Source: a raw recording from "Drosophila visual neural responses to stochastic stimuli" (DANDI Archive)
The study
The authors image neurons of the motion-detection circuit in the optic lobe of living fruit flies viewing visual stimuli. They alter ion channel expression in single cell types to ask how the timing of excitatory and inhibitory inputs relates to the speed tuning of the direction-selective T4 (light edges) and T5 (dark edges) cells.

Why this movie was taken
It is one recording of many, from a female fly that its label suggests is a genetic control (Tm3 driver, no manipulation). T4 and T5 express GCaMP6f, brighter when calcium rises (930 nm excitation). Left: fluorescence, fixed contrast. Right: dF/F against each pixel's 25th percentile in this clip, from -77.5% (black) to +543.6% (white), so no change is dark grey; dim pixels are damped. The clip covers 0 to 59.69 s, raw frames 1-780 of 12762, four averaged per frame (about 0.31 s), using the stated 13 Hz; the series header's 3 Hz is taken to be an error. Stimulus content and times are not stored; scale and orientation are unknown. Frames appear already motion-corrected, so black margins and jumps may occur; 19 strongly shifted raw frames were moved back. Horizontal stripes or uniform flicker are probably stray stimulus light. The clip was not chosen for its content and may be uneventful.

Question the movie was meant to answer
Does T4/T5 calcium signal change during this part of the session, and if so, when and where in the field?

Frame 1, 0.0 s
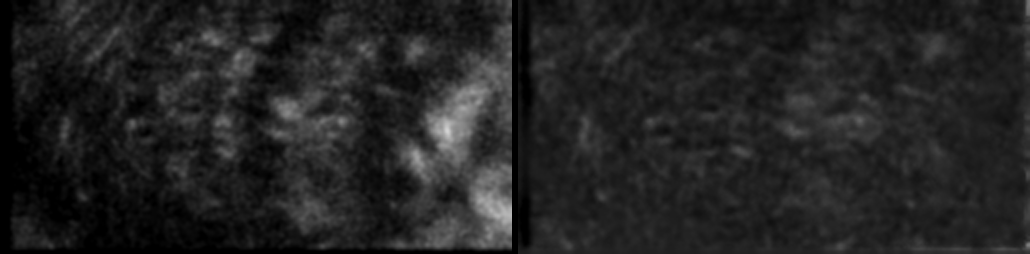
T4 and T5 cells are the fly's first strongly direction-selective neurons, and here GCaMP6f reports calcium in them. From other work, T4 dendrites lie in the innermost medulla and T5 dendrites in the outer lobula. Each cell compares inputs from neighbouring points of visual space, and its axon ends in one of four lobula plate layers according to preferred direction. For T4, Tm3 and Mi1 supply fast cholinergic excitation, while Mi4, C3 and CT1 supply inhibition. The relative timing of these inputs should help set which edge speed drives the cell best, so the study alters channels in single input types. This fly carries a Tm3 driver but apparently no manipulation, so it should show normal tuning.

At this moment most of the population sits close to its resting calcium, since dF/F is nearly uniform and low. A few small patches in the central neuropil are modestly raised, perhaps weak activity in a few processes, though one frame cannot separate that from noise. The large, bright masses at one edge barely stand out in dF/F, so their brightness reflects dense or strongly labelled tissue, not a response. Fine oblique strands elsewhere are probably neurites; I cannot assign neuropils or layers with confidence.

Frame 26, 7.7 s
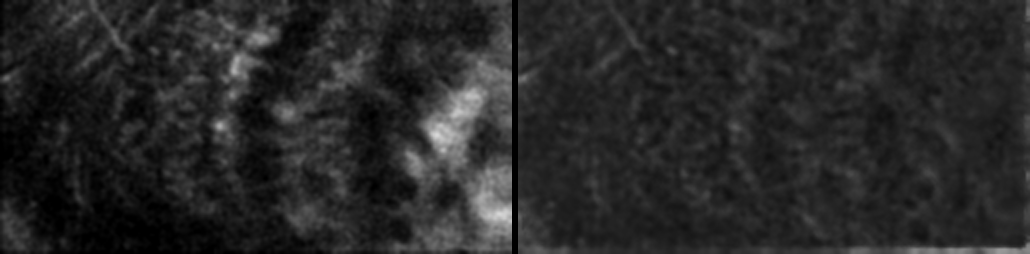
The fly's brain moves over these seconds, mostly in depth and once sharply sideways as well, carrying different slices of the T4/T5 processes through the image; I see no calcium response I can separate from that. The large labelled masses change outline, from solid at 0 s to an arch by 1.2 s, are dimmest near 4.3 to 4.9 s, then fill in again by 7.7 s. Calcium would brighten a structure without redrawing it. A straight neurite that was not visible at first also appears at 7.1 s and stays. Contractions of head muscles or the gut, or struggling, probably move the tissue, though the cause is not visible.

dF/F rises in scattered streaks and spots at 1.2 s, many along structural edges. At 4.6 to 4.9 s a whole strip bordering the dark gap rises while the masses darken; the tissue is then displaced within the plane, so the strip is probably misplaced tissue, not activity. dF/F is nearly flat again by 6.5 s. A brief response may be hidden there, but no compact group of terminals lights up and decays in place. The raised central patches at 0 s, which I took as possible activity, may equally reflect a different depth.

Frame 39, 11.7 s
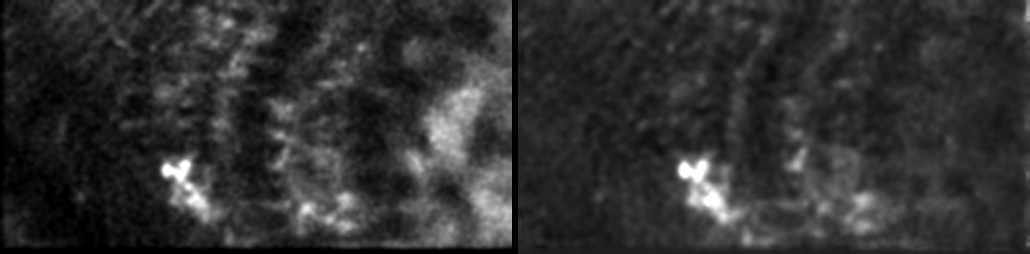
T4/T5 processes on both sides of the dark gap now fire the first convincing calcium response of the clip. From 7.7 to 10.5 s the population stays near resting calcium, with only faint, diffuse fluctuations. At 11.1 s the lowest processes across the gap begin to rise, more clearly than those of the central neuropil. By 11.4 s separate boutons are bright low in both groups, about equally at first. By 11.7 s a cluster of rounded, bouton-like spots in the central neuropil reaches the top of the dF/F range, a little higher up, while the group across the gap is already weaker.

The neighbouring large masses stay in place but soften and dim, and the oblique neurites fade, so the focal plane has probably shifted again. That could carry brighter processes into view, but the size, confinement and joint start on both sides favour calcium entry.

T4/T5 are retinotopic, so an edge crossing a small part of visual space could excite just such local groups. The two groups may be different layers or neuropils, but neither this nor the stimulus can be confirmed. Decay in place would strengthen the case for a response.

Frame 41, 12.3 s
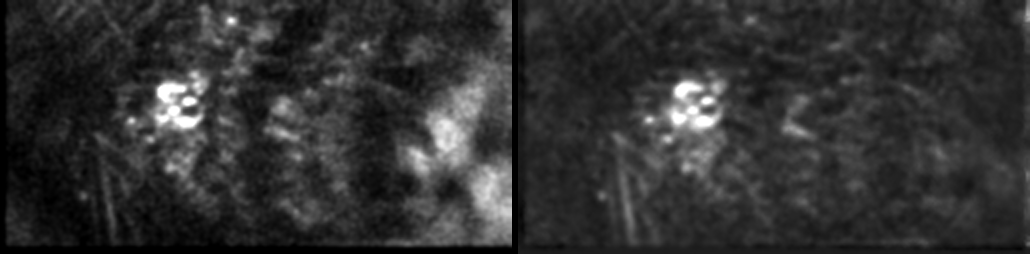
Calcium activity now sweeps along the neuropil, most likely because a moving edge excites neighbouring T4/T5 columns one after another. The lower boutons bright at 11.7 s have largely faded by 12.0 s, while those just above them stay active and a weaker group appears farther up. By 12.3 s this upper group is at the top of the dF/F range, as a cluster of separate bright spots, and only faint signal remains where the previous peak was. Across the dark gap, the weaker group's peak advances the same way by 12.0 s, then dims.

The large masses hardly move, so sideways drift cannot explain the sweep. Two groups advancing roughly together would fit retinotopic maps in separate layers or neuropils. What travels is probably the stimulus, not a signal spreading from cell to cell.

Straight neurites reappear beside the cluster, through calcium entry or a renewed depth shift, which could also exaggerate the fast fading. Still, this sequence strengthens the earlier reading of a true response.

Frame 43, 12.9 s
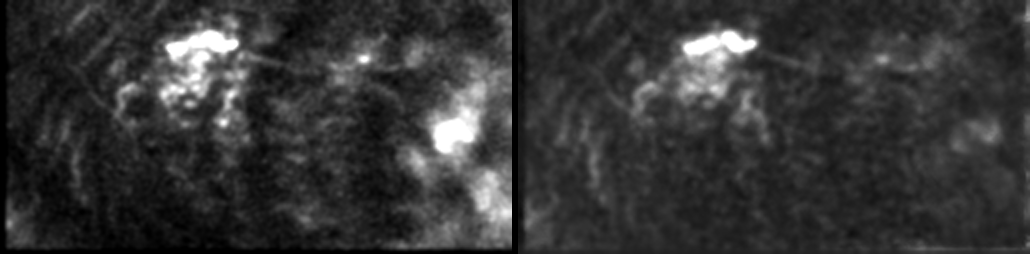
The calcium wave keeps advancing through the T4/T5 processes, and its front is now a narrow band lying across the direction of travel. At 12.6 s the lower boutons of the cluster dim while its upper members stay at the top of the dF/F range. By 12.9 s the peak has jumped farther up into that band, leaving a moderately raised zone where the boutons had been. This is what a moving edge should produce: a row of neighbouring columns excited nearly together, with columns behind it decaying over a few hundred milliseconds, plausible for GCaMP6f. Across the dark gap, a weak spot also appears farther up by 12.9 s, in keeping with the paired advance.

The focal plane is probably still shifting: the straight neurites are replaced by curved ones, looped processes appear beside the cluster, a thin neurite emerges across the gap, and one large mass brightens. Depth change may therefore distort the band's shape and the uneven pace, but hardly explains four successive peaks in order.

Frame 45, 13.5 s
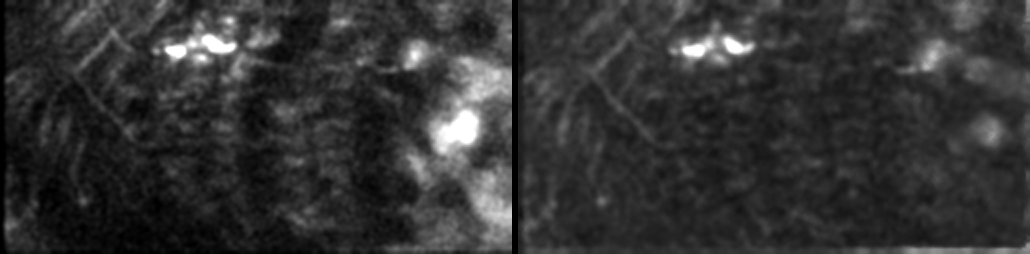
The wave of T4/T5 calcium has stopped advancing in the main group, and its front now declines in place. The band that lit up at 12.9 s keeps its position at 13.2 s while the boutons behind it fall almost to background. By 13.5 s the middle of the band has dimmed, leaving two compact active clusters, probably groups of terminals with stronger or longer-lasting calcium. A moving edge would do this if it had stopped, left the screen or passed beyond the columns in this plane. The pace did not slow beforehand, so a gradual halt is unlikely. Decay in place supports a true response, though the clipped display hides the true peak.

Across the dark gap, the faint front reached the matching level at 12.9 s and then fades too, so the two groups ended their advance about together. A small mass beside the large masses rises and holds through 13.5 s, but it lies outside the strip the weak front climbed and brightens along with one of the large masses. It is therefore more likely a depth change than a second target of the edge.

A branched, straight neurite sharpens beside the cluster, so depth is probably still shifting and may hasten the boutons' apparent decay.

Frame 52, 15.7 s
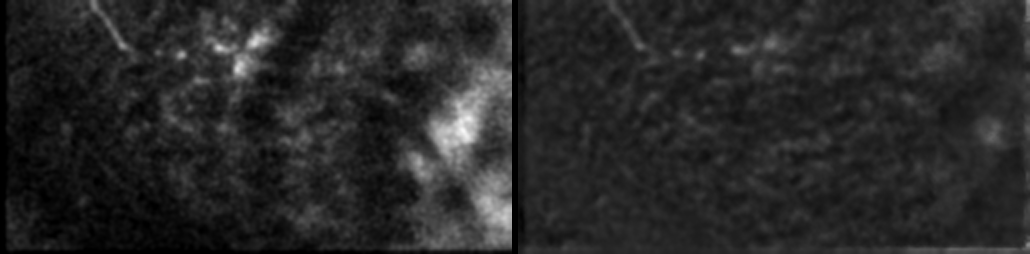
The T4/T5 terminals at the wave's end point now return toward resting calcium without passing activity to their neighbours. Both clusters keep their places as they fade, from beyond the display limit at 13.5 s to roughly 200 to 275% dF/F at 14.5 s and about 110% by 15.1 s. This decay in place is the best evidence yet for a true response. It takes over a second, slower than in the boutons behind. Calcium entry may have tapered here, a larger load may take longer to clear, or the plane may now cut these bright boutons more squarely, which would keep them visible as calcium falls.

The small mass beside the large masses fades more slowly than the clusters and is still raised at 15.4 s. Because it lies outside the strip that took part in the wave, it probably says little about the edge.

A branched process beside the clusters stands out briefly at 15.4 s. By 15.7 s the straight neurite has changed, the large masses are dimmer, and the small mass drops abruptly, so a depth shift may explain that last step.

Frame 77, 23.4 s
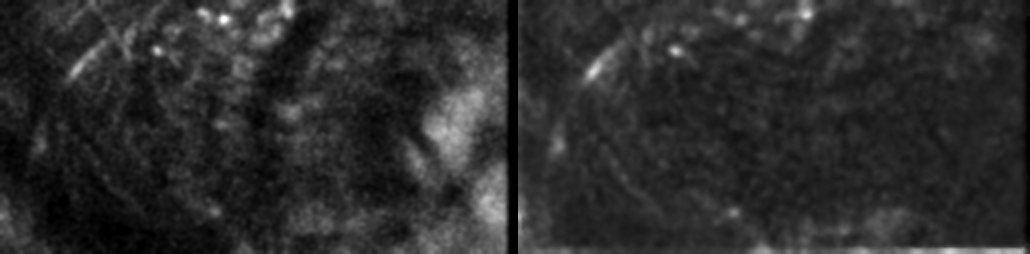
The fly's tissue shifts back and forth in depth here, while the T4/T5 population shows no new calcium wave until the very end. The terminals where the earlier wave ended stay visible and rise to about 150 to 215% dF/F at 17.8 and again at 19.4 s, each time falling back by about half or more within a frame. The straight neurite beside them brightens at 17.5 and 19.4 s, so a return of the plane to these boutons explains the rises better than separate responses. At 19.7 s the small mass beside the large masses is gone and a long, thin neurite is visible on the far side of the neuropil. By 20.9 s the earlier view has largely returned, small mass included.

By 22.2 s a larger displacement brings in a fan of parallel neurites, and by 23.4 s one stout neurite and a curved process stand out, probably axons or primary neurites bordering the neuropil. Their high dF/F mostly reflects arrival in the plane. A few boutons near them are also bright; calcium may contribute there. At 23.4 s the lowest processes across the dark gap also begin to rise weakly, where the first wave started, which may be the onset of a new response.

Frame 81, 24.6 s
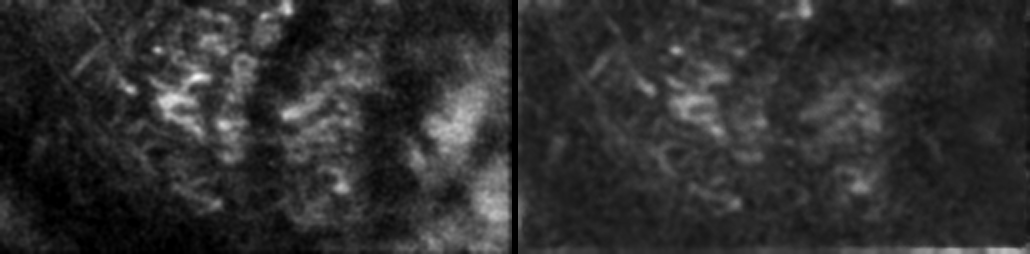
T4/T5 processes now carry a second calcium wave, following much the same path as the one at 11.7 to 12.9 s. At 23.7 s the lowest boutons of the main neuropil jump to the top of the dF/F range, and a group across the dark gap rises at the same level. By 24.0 s activity spreads upward in both. At 24.3 s the main peak lies well above its starting point, and by 24.6 s a wider set of looped terminals is active while the lowest boutons are only weakly raised.

A moving edge crossing neighbouring columns would produce this order. Both groups clearly advance together here, this time at similar strength, which supports paired retinotopic maps; they may be dendrites and terminals of the same cells in two neuropils, but that is a guess.

The stout neurite fades and fine loops sharpen, so depth is also changing and may shape the later, more modest rises. The large masses hold position, arguing against sideways drift.

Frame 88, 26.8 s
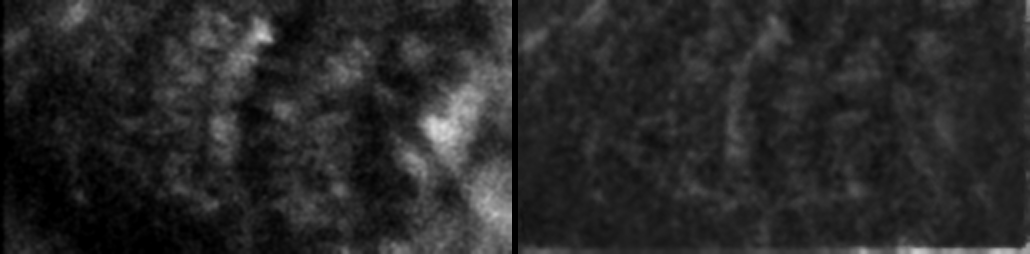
The second calcium wave runs to completion, with T4/T5 terminals on both sides of the dark gap excited in step before returning toward rest. At 24.9 s separate boutons in the upper part of both groups light up, and by 25.2 s both peaks have moved farther up, the main one to the edge of the imaged field, while the looped terminals behind it dim. This joint advance strengthens the paired-map reading: one edge probably drives matching positions in two layers or neuropils.

By 25.8 s both peaks have largely faded, faster than the first wave's end clusters, as expected if the edge kept moving past these columns. A depth change could also shorten the decay.

A ring of terminals well behind the front rises modestly at 25.8 s and soon fades, perhaps late activity or a shift in plane. By 26.8 s fine processes blur while a strip bordering the gap stays weakly raised. With the large masses sharper, this is probably depth movement, not a new response.

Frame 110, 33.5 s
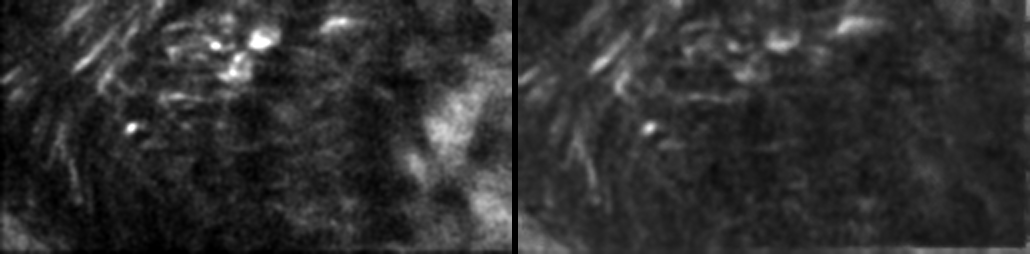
T4/T5 cells stay near resting calcium for most of this interval, then a local group of terminals probably becomes active by 33.5 s. From 28.0 to 31.4 s the boutons bordering the dark gap largely keep their places with no strong dF/F rise, so nothing follows the second wave in the meantime. By 32.3 s a small branched process across the gap and a pair of boutons on the far side of the neuropil are weakly raised.

At 33.5 s two upper boutons, recognisable since 28.0 s, brighten where they were while those lower in the same row fade from view. A process across the gap is raised at a similar level, as in the paired waves, and one of the far boutons brightens further. However, the fan of neurites seen near 22 s returns and the large masses dim, so a depth shift clearly contributes. The terminals' dF/F is only moderate, and no ordered advance is seen, so a third wave remains unproven.

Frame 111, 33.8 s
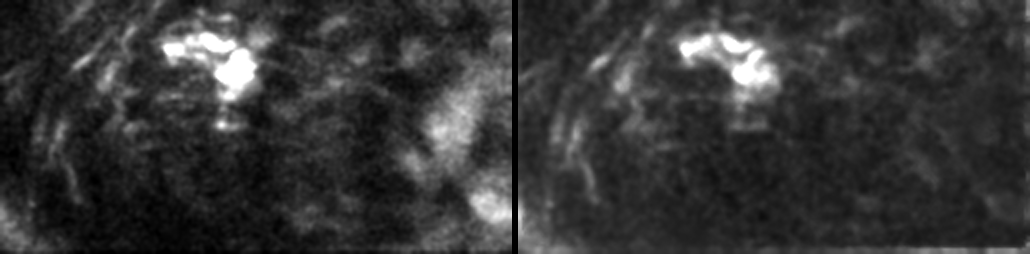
A strong calcium response now probably begins in the T4/T5 terminals, settling much of the doubt left at 33.5 s. Within one frame, about 0.3 s, an arc of boutons reaches the top of the dF/F range. Several were already faintly visible at 33.5 s and brighten in place, so this looks like calcium entering existing terminals rather than new ones arriving in the plane. GCaMP6f is fast enough for such a rise. The arc runs mostly across the path of the earlier waves, as expected if an edge drives a row of neighbouring columns almost together, and weaker activity trails below it.

The brighter of the two upper boutons and the process across the gap fade just as the arc lights up. The paired advance of the second wave is therefore absent so far, and their rise at 33.5 s may have been largely depth. The far bouton also disappears and the neurites change, so the plane is still shifting. Travel remains unproven.

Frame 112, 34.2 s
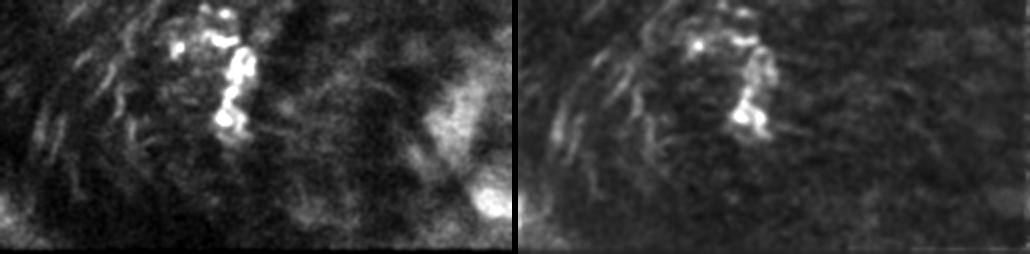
Calcium activity now moves through the T4/T5 terminals in the opposite direction to the two earlier waves, and along a different strip of the same neuropil. The arc active at 33.8 s has dimmed: one end shrinks to a single bouton, and the limb nearest the dark gap fades to a moderately raised loop. Meanwhile the boutons below it, only faintly raised at 33.8 s, reach the top of the dF/F range. I called that weak lower activity trailing, but it was probably the leading edge. These boutons belong to the row bordering the gap, whereas both earlier waves climbed mainly through the strip next to it, farther from the gap, which is quiet at this level.

An edge moving the opposite way would produce this order. Because each T4/T5 cell prefers one direction, the reversal should recruit a different subtype. In other work, lobula plate layers with opposite preferred directions lie side by side [PMC5582866], so this is probably a neighbouring layer of terminals, not intermingled dendrites; orientation is unknown, so I cannot say which pair of layers.

The large masses hardly move sideways, but neurites still change, so depth may contribute. Small spots above the arc are also active, and no clear partner rises across the gap. With only one step seen, the reversal remains provisional.

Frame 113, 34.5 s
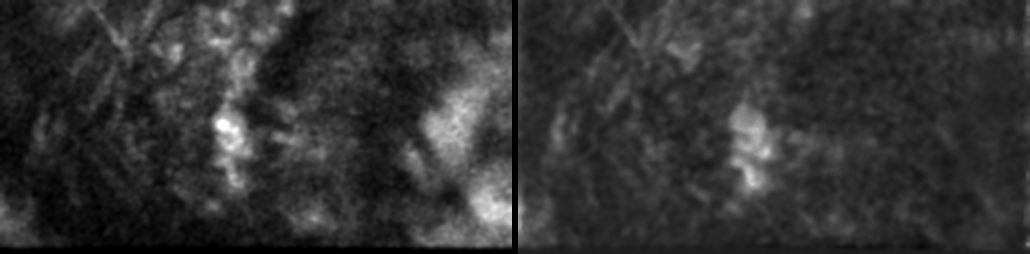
The reversed calcium wave takes a second step through the T4/T5 terminals, which strengthens the reading of an edge moving opposite to the two earlier ones. The loop that was moderately raised at 34.2 s is now near background, and the boutons that were at the top of the dF/F range have dropped to a moderate level. Terminals just below them, only weakly raised before, now hold the highest dF/F of the group. Three successive positions in order, from the arc at 33.8 s, are hard to explain by chance.

Across the dark gap, processes level with the active group brighten faintly, perhaps the partner that was missing at 34.2 s, though dF/F there is barely above the background.

The new front is weaker than the previous one, perhaps because these columns were driven less or calcium is still rising. A depth shift could also contribute: boutons look softer, the upper clusters lose their sharp spots, and a straight neurite reappears on the far side, while the large masses stay in place.

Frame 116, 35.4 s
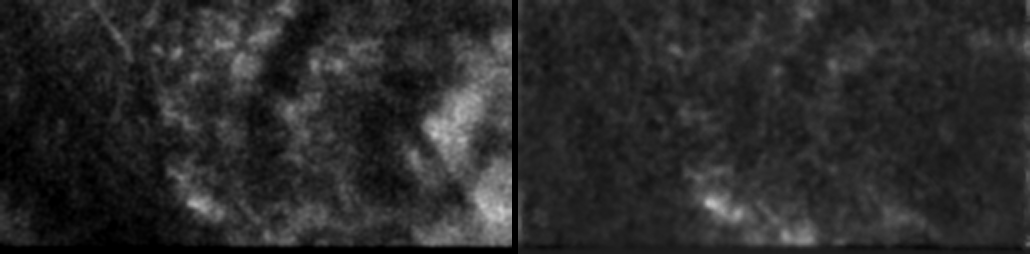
The reversed calcium wave runs on through the T4/T5 processes to the lower edge of the imaged field, which makes an edge moving opposite to the two earlier ones the likeliest cause. At 34.8 s the front boutons brighten further and new ones light up just below, so their weakness at 34.5 s was probably calcium still rising. By 35.1 s the front has split into two lower groups, a looped process on the side away from the dark gap and a strip at the field's edge, while tissue behind is near background. By 35.4 s the loop shrinks to a bouton cluster and the strip dims.

Through the middle of the neuropil this wave kept to the row bordering the gap, where dF/F peaked near 300% on average against 90% in the strip beside it. The two earlier waves had the opposite bias, about 340 against 110% and 170 against 90%. Neighbouring terminal layers with opposite preferred directions explain this better than intermingled dendrites. Only at the ends of the field, as in the lower loop, do the two paths overlap.

Across the gap, processes stay weakly raised, far below the main row, so a clear partner is still missing. The loop's sudden appearance and the fading neurites suggest depth also shifted.

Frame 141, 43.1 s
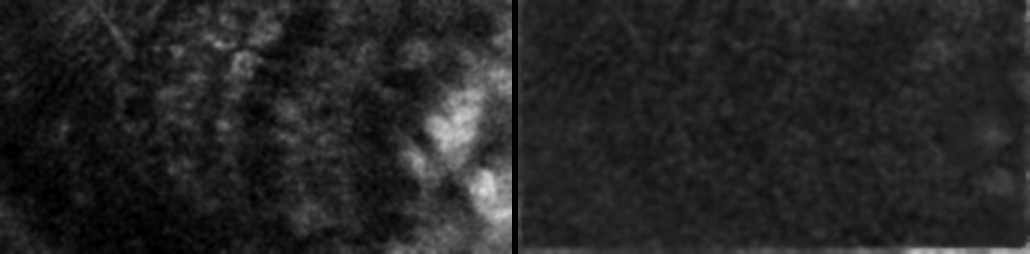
The T4/T5 population returns to resting calcium after the reversed wave, as expected once the edge has passed beyond these columns. The lower boutons that ended the wave are near background by 35.7 s, and no ordered rise follows anywhere in the interval.

At 36.6 s the fan of stout neurites returns on the far side of the neuropil, together with sharp upper boutons, then fades over the next second. As near 22 s, parallel neurites appearing together point to a depth shift, probably from the fly moving. A larger movement follows at 38.2 to 39.4 s: the large masses dim, change outline and shift as they did near 4 to 5 s, and dF/F rises in scattered streaks and in one bouton beside the gap near the upper edge. Extra calcium in that bouton cannot be excluded, but nothing travels.

From 40.3 s the plane settles. A small upper bouton cluster, in the place where the first wave ended, stays modestly raised at roughly 50 to 100% dF/F until 42.5 s and is weak by 43.1 s, while everything else is near rest. It neither travels nor has a partner, and the same boutons stood out whenever the tissue took up this position before, so depth explains it better than a new response.

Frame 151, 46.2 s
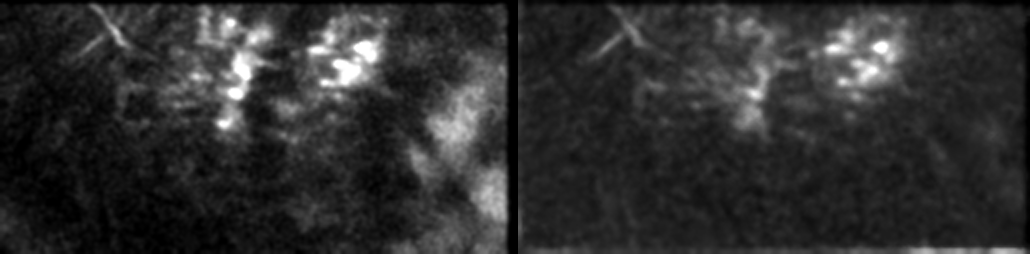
T4/T5 processes on both sides of the dark gap now probably carry a new calcium wave, entering from the upper edge of the field and heading the same way as the reversed wave. Through 45.2 s the population stays near resting calcium, with only a brief, weak upper spot at 43.7 s. At 45.5 s both groups brighten at the upper edge, and by 46.2 s activity reaches well below it in both. An edge entering these columns' receptive fields would do this. The strong rise across the gap supplies the partner that was nearly absent in the reversed wave and supports paired retinotopic maps.

A ring-shaped bouton beside the gap, recognisable since 43.1 s, brightens in place, and a small patch nearby changes little, both favouring calcium entry. Still, a branched neurite appears and the large masses soften, so depth has shifted too. With only two positions seen, the direction is provisional.

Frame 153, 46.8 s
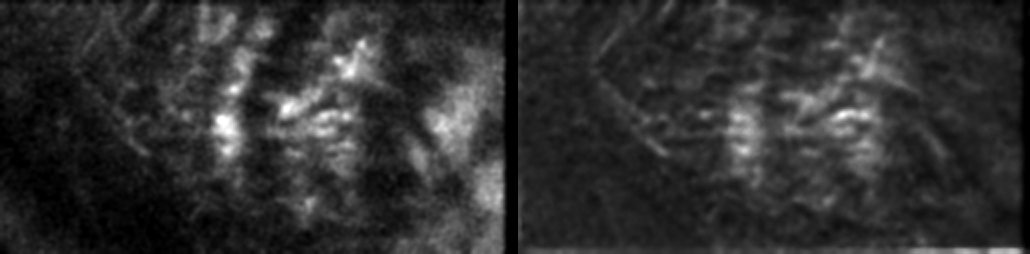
The new calcium wave keeps travelling down through T4/T5 processes on both sides of the dark gap, confirming the direction that was provisional at 46.2 s. By 46.5 s the main group's peak has moved into boutons that were only moderately raised before. Across the gap, the upper cluster drops from the top of the dF/F range while processes that had been near background light up below it. By 46.8 s activity reaches lower in both groups, and the tissue behind is fading.

One edge crossing matching retinotopic positions would drive this joint advance. In the main neuropil it keeps to the row bordering the gap, as the reversed wave did, and largely spares the strip beside it that carried the two upward waves. That is what a layer of terminals preferring this direction should do. Across the gap, the front is oblique at 46.5 s, with processes beside the gap leading, perhaps because the columns run at an angle to the image plane.

dF/F is weaker and spread over more processes by 46.8 s, so calcium may be less concentrated or still rising at the front. The branched neurite gives way to a long, bent one, so depth is also changing and may contribute, while the large masses largely hold position.

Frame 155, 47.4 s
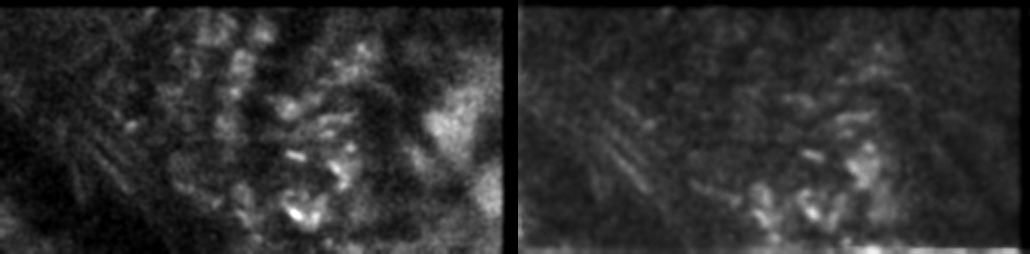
The calcium wave takes another step down through the T4/T5 processes on both sides of the dark gap, then begins to weaken. At 47.1 s compact groups that were near background at 46.8 s jump to or near the top of the dF/F range, while the main group's previous peak falls almost to rest. One edge reaching the next columns would drive this joint advance. Across the gap, active processes near the large masses lie higher than those beside the gap, so the front stays oblique, supporting a retinotopic axis tilted to the image plane.

By 47.4 s dF/F has fallen in both groups, with the strongest remaining signal in the lowest boutons, as if the wave is nearing its end in this plane. A short, rod-shaped process, faint at 46.8 s, brightens and fades in place, favouring calcium entry. However, parallel neurites replace the bent one, so depth is shifting too and may have hastened the decline.

